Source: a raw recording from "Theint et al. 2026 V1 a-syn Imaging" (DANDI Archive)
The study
Lewy body dementias involve alpha-synuclein aggregates in cortical neurons and impaired visual perception. Thy1-jRGECO1a mice were injected in primary visual cortex (V1) with alpha-synuclein pre-formed fibrils, which seed aggregates, or a control solution, and imaged awake through a cranial window over the following months.

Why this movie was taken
It is one of many recordings of spontaneous or visually evoked activity, not chosen for what it shows. The mouse is awake and head-fixed, 5 months after injection; the file does not say which injection. Two-photon imaging of upper-layer V1 shows jRGECO1a, a red calcium indicator that brightens in neurons and their processes when they fire; it does not report aggregates. Left: fluorescence, fixed contrast. Right: same field, dF/F against each pixel's 30th percentile in this clip, 0% (black) to +60% (white), smoothed; faint flickering grain is photon noise. By protocol, gratings drifting in one of 8 directions were shown to the opposite eye for 1 s, with 3 s of gray between; onset times and directions are not in the file. Excerpt of 59.6 s, 150 frames 0.4 s apart, each averaging 4 raw frames (10 Hz). Sideways motion was aligned; motion in depth and bleaching were not corrected. Pixels 1.1 µm; the picture may be rotated or mirrored.

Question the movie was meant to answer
What activity, if any, do V1 neurons and their processes show while gratings are presented, and where and when in the field?

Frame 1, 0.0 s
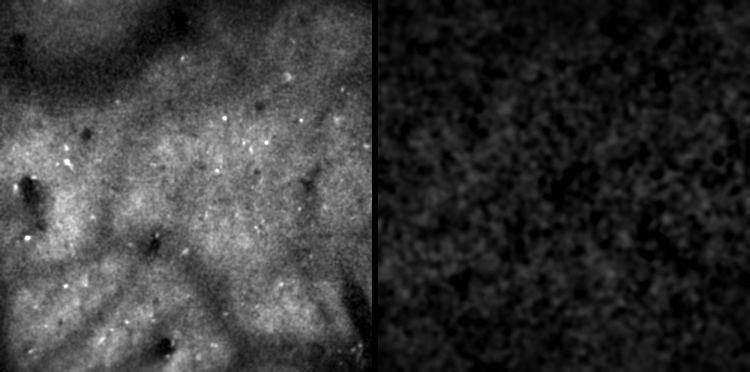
This is the upper layer of visual cortex in an awake mouse, a felt of dendrites, axons and synapses fed by blood vessels. Here jRGECO1a fills the neuropil with a diffuse glow, while large unlabelled vessels at or above this plane probably make the dark bands and holes. Few cell bodies stand out, so the plane probably lies in layer 1 or high layer 2/3, where the apical tufts of deeper pyramidal cells mix with incoming axons. The scattered bright specks could be jRGECO1a held in lysosomes, a known habit of this indicator, or autofluorescent lipofuscin; they cannot be read as alpha-synuclein aggregates.

When a neuron fires, calcium enters through voltage-gated channels, binds the indicator and brightens it within tens of milliseconds, with decay over several hundred. In healthy V1, a drifting grating drives cells tuned to its direction, and running or arousal adds broader neuropil activity. The recording can show whether such responses occur here, five months after an injection of fibrils or control that we cannot tell apart.

At this moment the tissue is near its baseline: dF/F shows only weak, unstructured grain, with no active soma, dendrite or coordinated neuropil rise. Whether a grating is on is unknown.

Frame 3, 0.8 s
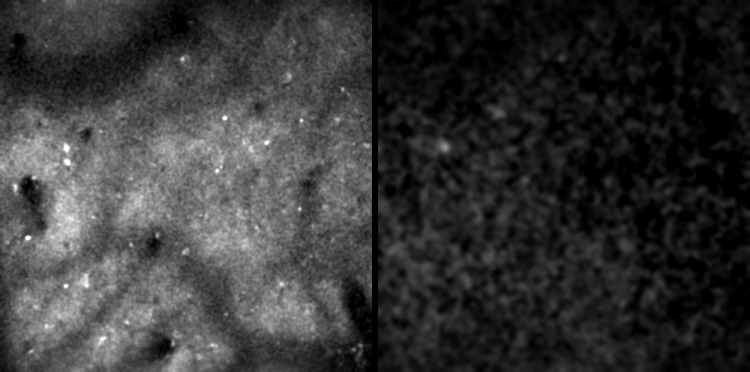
The visual cortex goes through a brief shared rise in neuropil signal. At 0.4 s the neuropil stands about 10% above its resting level across nearly the whole field, most strongly in the lower part, and by 0.8 s about half of that rise is gone. Calcium entering many fine processes during a volley of synaptic input would look like this, since jRGECO1a falls by half in about 0.4 s once a grating ends [PMC4846379]. Within the rise, a patch roughly 15 µm across below the left vessel brightens more than its surroundings, which a uniform change in light would not produce. One event cannot show whether a grating caused it.

The other focal rise, left of centre at 0.4–0.8 s, sits on one of the persistent bright specks. Other specks fade or appear over the same interval, notably a small cluster near the middle of the field that largely disappears. Such simultaneous changes in compact structures suggest small movements of the awake brain in depth, carrying probable lysosomal deposits into and out of focus.

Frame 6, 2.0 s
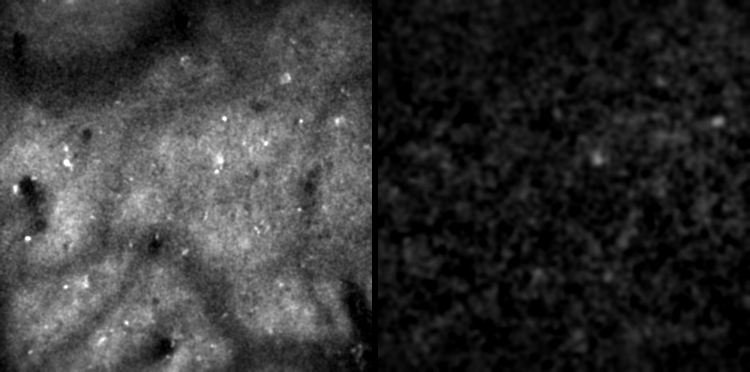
The neuropil dims across almost the whole field at 1.2 s, then returns to near baseline by 1.6–2.0 s. A pause in shared synaptic input could lower calcium, but such a brief dip across nearly every structure fits a small depth movement at least as well, so I would not call it a neural event.

A few small structures then brighten separately. A ring about 10 µm across near the upper vessel is strongest at 1.6 s and has largely faded in dF/F by 2.0 s. Its dark centre suggests a small soma with indicator excluded from the nucleus, or a process cut across. The central cluster that had vanished by 0.8 s returns, peaking at 2.0 s with a spot near the right edge. Their staggered timing leaves room for sparse local calcium entry, so my earlier preference for motion is less secure, though refocusing remains possible. No dendrite or group of cells activates together as a clear grating response would.

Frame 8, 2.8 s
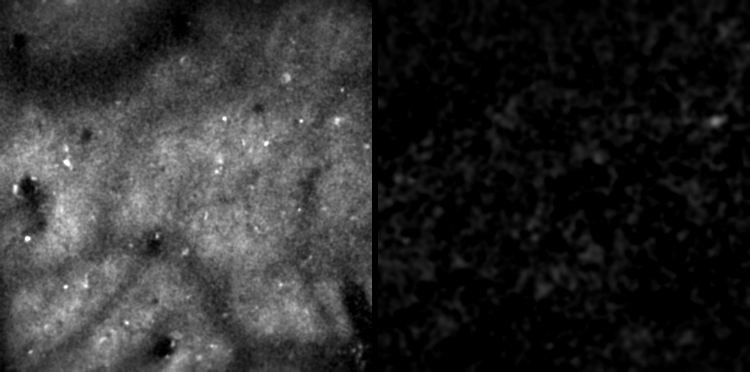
Only one small structure, near the right edge, stays clearly active while the surrounding cortex quiets. Its jRGECO1a signal is strongest at 2.4 s and still raised at 2.8 s, whereas the central cluster has begun to fall by 2.4 s and is barely above the grain at 2.8 s. If these are calcium signals, the cluster's fall fits the end of a brief burst, with calcium pumped out and the indicator unbinding over several hundred milliseconds. The right-hand spot would then need repeated firing or prolonged calcium entry, perhaps in a bouton or a dendrite cut across.

The neuropil settles broadly to its resting level by 2.8 s. A spot that stays bright through this quieting cannot be explained by overall brightness alone, but a depth shift could still favour one structure while defocusing others. With no soma, extended dendrite or wide neuropil joining in, nothing in this interval resembles a population response to a grating.

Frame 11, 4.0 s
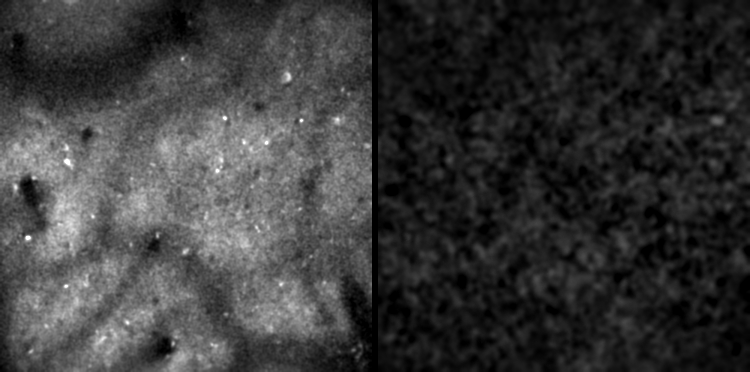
The cortex stays quiet until 3.6 s, then the neuropil begins to brighten across nearly the whole field, reaching about 6% above rest at 4.0 s. This comes one protocol cycle after the first rise, which also stood at about 5% at 0.0 s before its peak at 0.4 s, so a second volley of grating-driven input may be starting. Two events are too few to tell, and the rise has no active soma. It extends over the upper vessel, where little indicator-filled tissue lies, so deeper out-of-focus fluorescence or screen light could contribute alongside calcium in the plane.

The spot near the right edge stays raised through 3.6 s and is falling at 4.0 s, as the neuropil rises. If it is calcium, more than a second of elevation suggests repeated firing in one small process rather than a single spike. Its independence from the neuropil rules out a uniform brightness change, but not refocusing. The ring near the upper vessel also changes shape, which suggests that some depth movement is present.

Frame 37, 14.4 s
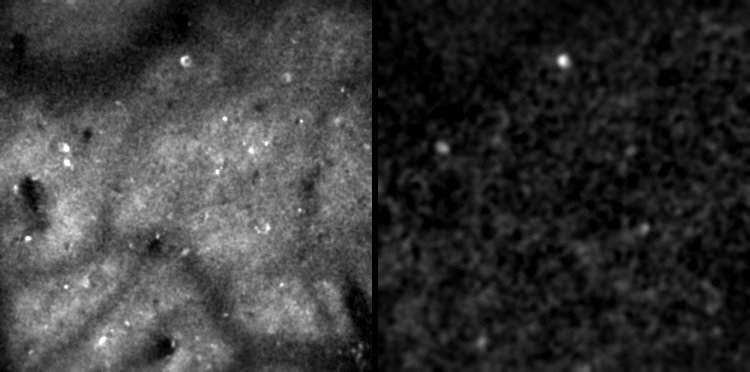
The cortex produces three further shared neuropil rises, exactly one protocol cycle apart. The neuropil peaks at 4.4, 8.4 and 12.4 s, at about 12%, 12% and 17% above rest, each time rising and falling within about 1.2 s. With the first rise at 0.4 s, four in a row now keep a 4 s spacing, which makes grating-locked input likely although onsets are unknown. The patch below the left vessel brightens more than its surroundings at each peak, reaching about 25% at 12.4 s, as local calcium entry in a dendrite or small soma would. The relative rise is not weaker over the upper vessel, so some of the diffuse part may be screen light or deeper fluorescence.

A rise at 6.8 s falls between these peaks and coincides with a flare of the pair of specks by the left vessel, so arousal-related input or movement adds to the locked rises. After the largest peak almost everything drops below baseline at 13.2–14.0 s, which vessels dilating and absorbing light, movement or quieting of input could cause.

Other small structures keep their own timing: a speck at the left vessel's edge flares at 10.0–10.8 s and fades after 11.2 s, and by 14.4 s the upper-centre point has become a bright ring while the spot to its right has faded. Refocusing competes with firing for these.

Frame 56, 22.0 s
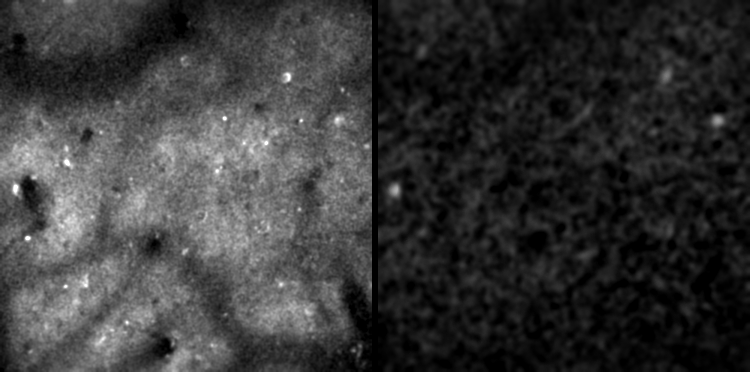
The cortex keeps its 4 s rhythm, with shared neuropil rises at 16.4 and 20.4 s, each about 11% above rest. The patch below the left vessel again responds locally on both occasions (19% and 17%), which strengthens the case for grating-driven calcium entry. A second bump at 17.6 s lies off the rhythm and comes with flares of the upper-centre ring and the left-vessel specks, so movement or arousal probably contributes there.

Between the two locked rises the tissue goes through a deep, uniform dimming, about 9% below rest at 19.6 s. The fine structure stays in focus and vessels dim in similar proportion to neuropil, so absorption by dilating vessels is as plausible as movement in depth. The swift return by 20.4 s is no argument against a vascular part, because the next locked rise begins there.

The ring and the left-vessel pair tend to brighten together, as at 17.6 s, while the right-edge and vessel-edge spots are bright at 22.0 s. Such grouping suggests two depths alternately in focus, so my calcium-like reading of the vessel-edge flare is less secure. The right-edge spot could still be local calcium entry.

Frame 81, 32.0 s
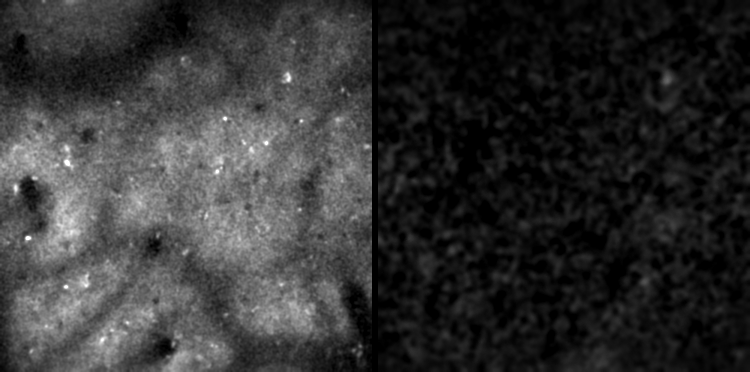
The cortex produces two more shared neuropil rises on the 4 s rhythm, at 24.4 and 28.4 s, each about 10–11% above rest, and a further one is starting at 32.0 s. With the earlier peaks every cycle is now occupied, so the rises follow the protocol interval itself rather than every second grating. That fits input that does not depend strongly on direction. The patch below the left vessel brightens each time and stays raised at 28.8 s as the diffuse signal falls, a lag that local calcium clearing from a process would give and passing screen light would not.

An extra bump at 25.2 s lies off the rhythm and comes with flares of the upper-centre ring and the left-vessel pair, which points to movement or arousal. The signal drops to just below rest at 29.2–29.6 s and recovers by 30.0 s, too fast for vessel dilation to be the whole cause.

At 28.8 s the upper-centre ring, the spot to its right and the vessel-edge spot are all raised, so a simple picture of two alternating depths is too simple. The right-edge spot is raised at 26.4–27.6 s and again at 30.0–31.6 s while the neuropil is low, repeating its early behaviour. Local calcium entry or refocusing could explain it.

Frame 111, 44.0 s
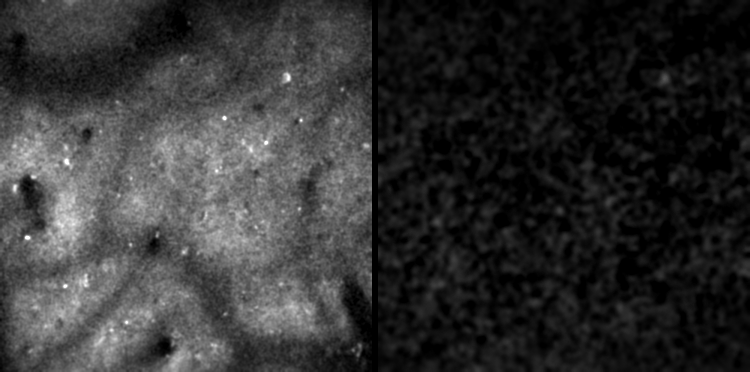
The cortex keeps responding once per protocol cycle, with shared neuropil rises at 32.4, 36.4 and 40.4 s, each about 9–11% above rest, and another beginning at 44.0 s. The patch below the left vessel brightens locally at each of the three peaks (15–17%), so the rhythm has a local component that a uniform change in light cannot supply. The diffuse part is relatively as strong over the upper vessel as over the neuropil, so it cannot by itself be taken as calcium in this plane.

A separate rise at 34.8 s lies off the rhythm and comes with flares of the upper-centre ring, the left-vessel pair and a central structure, as movement or an arousal-related event would. A shallow dimming of 2–5% lasts from 41.6 to 43.6 s and ends as the next rise begins. It is slow enough for vessel dilation after the stimulus to contribute.

The upper-centre ring flares strongly at 40.8 s and fades through 41.6 to 42.0 s, outlasting the neuropil, as firing of a small soma would. However, the pair by the left vessel brightens with it, and the spot to its right peaks as it fades, so refocusing remains possible.

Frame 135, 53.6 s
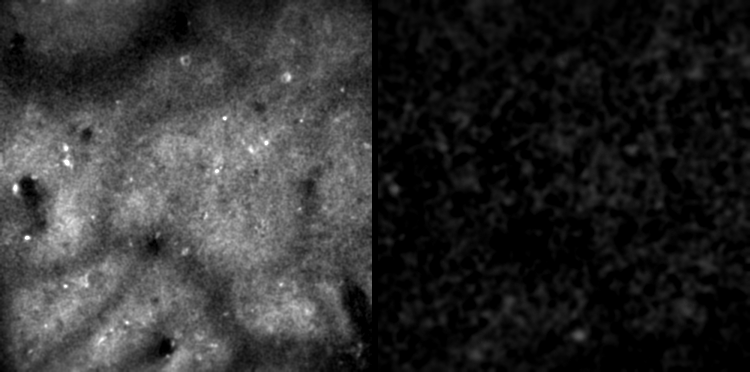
The cortex again produces one shared neuropil rise per protocol cycle, peaking at 44.4, 48.4 and 52.4 s at about 8–10% above rest. The patch below the left vessel joins each time, by 18%, 19% and 11%, and falls back over about a second, as calcium in a dendrite or small soma would. This steady repetition makes grating-locked input the likeliest cause of at least the local part.

Between the last two peaks the neuropil lies a few percent below rest from 49.6 to 51.6 s, a long but shallow dimming. Vessel dilation could help sustain it. Its abrupt end at 52.0 s is the start of the next locked rise, so the speed of recovery does not point to movement.

A speck at the left vessel's edge is raised at 49.2–49.6 s and again at 53.6 s, and a lower-field spot appears at 53.6 s. Brief local calcium entry is possible. The upper-centre ring is sharply outlined again without a clear dF/F rise, which suggests refocusing rather than firing.

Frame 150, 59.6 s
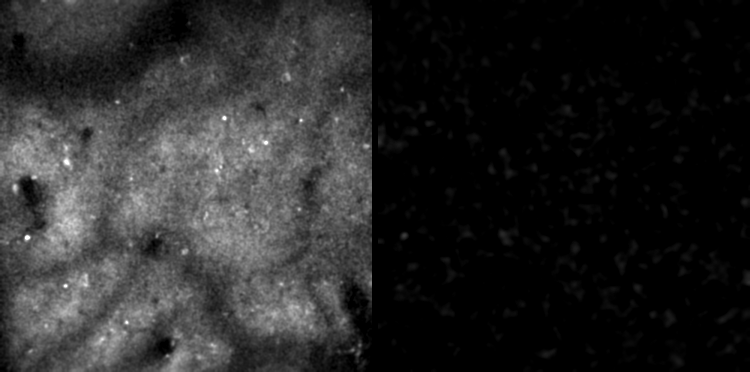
The cortex gives one last shared neuropil rise on the 4 s rhythm and then ends quiet. The neuropil climbs at 56.0 s, peaks at 56.4 s about 9% above rest and is back near rest by 56.8 s, most slowly in the lower field. The patch below the left vessel rises with it by 18%. This is the fifteenth consecutive cycle with such a rise, so the rhythm is grating-locked in all likelihood, although the logged onsets are missing.

A much smaller change follows at 57.6–58.4 s, only 2–4% above the preceding low, and shifts from the upper to the lower field. It is too weak to count against the rhythm. Brain tilt, movement during the scan or arousal-related input could cause it.

The upper-centre ring and left-vessel pair brighten together at 58.4 s, as at 40.8 s, while the spot to the ring's right weakens, so refocusing is likelier than firing of a small soma. By 59.2 s nearly everything is below baseline except a speck below the left vessel. No single frame shows a tuned soma.

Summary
In upper-layer V1, dendrites, axons and synapses form a dense neuropil, and calcium entry during firing brightens its jRGECO1a. Here the neuropil gave a brief shared rise once every 4.0 s, the protocol interval, in all 15 cycles: at 0.4, 4.4, 8.4, 12.4 s and so on to 56.4 s. Each rise was about 10% (8–17%) and lasted about 1.2 s.

Averaged over the cycles, thin branches and small patches in the lower field brightened more than their surroundings: a forked process and a 15 µm patch below the left vessel, a branch about 80 µm long in the lower right, and one of 40 µm along the lower edge. These look like dendrites, and their extra signal faded over about a second, in keeping with jRGECO1a's decay in V1 [PMC4846379].

Smaller rises off the rhythm (6.8, 17.6, 25.2 and 34.8 s) came with flares of the upper-centre ring and left-vessel specks, which suggests movement or arousal. Dimmings were deepest at 13.6 and 19.6 s (8–9%).

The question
The movie mostly answers this. V1 neuropil and some probable dendrites were active in step with the grating interval, most strongly in the lower field. The same fine pattern appears in odd and even cycles. Recordings in darkness, one from this mouse at 2 months and one from another mouse, lack a repeatable pattern. The local part cannot be uniform stray light. No sideways shift or change of sharpness follows the rhythm, so movement is unlikely to cause it. The diffuse part is less certain: relative to resting brightness it is larger over the dark upper vessel rim (14%) than over mid-field neuropil (9%), so screen light or deeper out-of-focus fluorescence probably adds to it. In other mice, neuropil responds to gratings more reliably than nearby somata [PMC5519560]. The branches responded in nearly every cycle, so they are not sharply direction-selective, but tuning cannot be measured without directions. I saw no clearly tuned soma and no spreading wave. The right-edge spot (2.0–4.0, 22.0–23.6, 26.0–28.0 and 30.0–31.6 s), the ring and the vessel-side pair are ambiguous. Nothing here indicates which injection was given or shows its effect.

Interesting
1. Thin branches follow every cycle with little sign of direction preference. They could be apical tufts pooling visual input, or carry an arousal response to each stimulus. I am confident of the locking and fairly confident that it is calcium. Align to logged onsets and directions, and omit some gratings.

2. The diffuse rise has a component that is too strong over dark vessels. Stray screen light or fluorescence from below could supply it. My confidence that it is not all in-plane calcium is moderate. Repeat with the laser off and the screen on.

3. Field-wide dimmings scale similarly over vessels and neuropil, and most end where the next locked rise begins. Vessel dilation is a candidate, since gratings lower the fluorescence of calcium-insensitive GFP in V1 neurons [PMC12119086]. Movement or input quieting are alternatives, and the fast recoveries at 14.4 and 30.0 s favour these. My confidence in a vascular part is low to moderate. Image a vessel dye, a stable fluorophore and running or pupil size together.

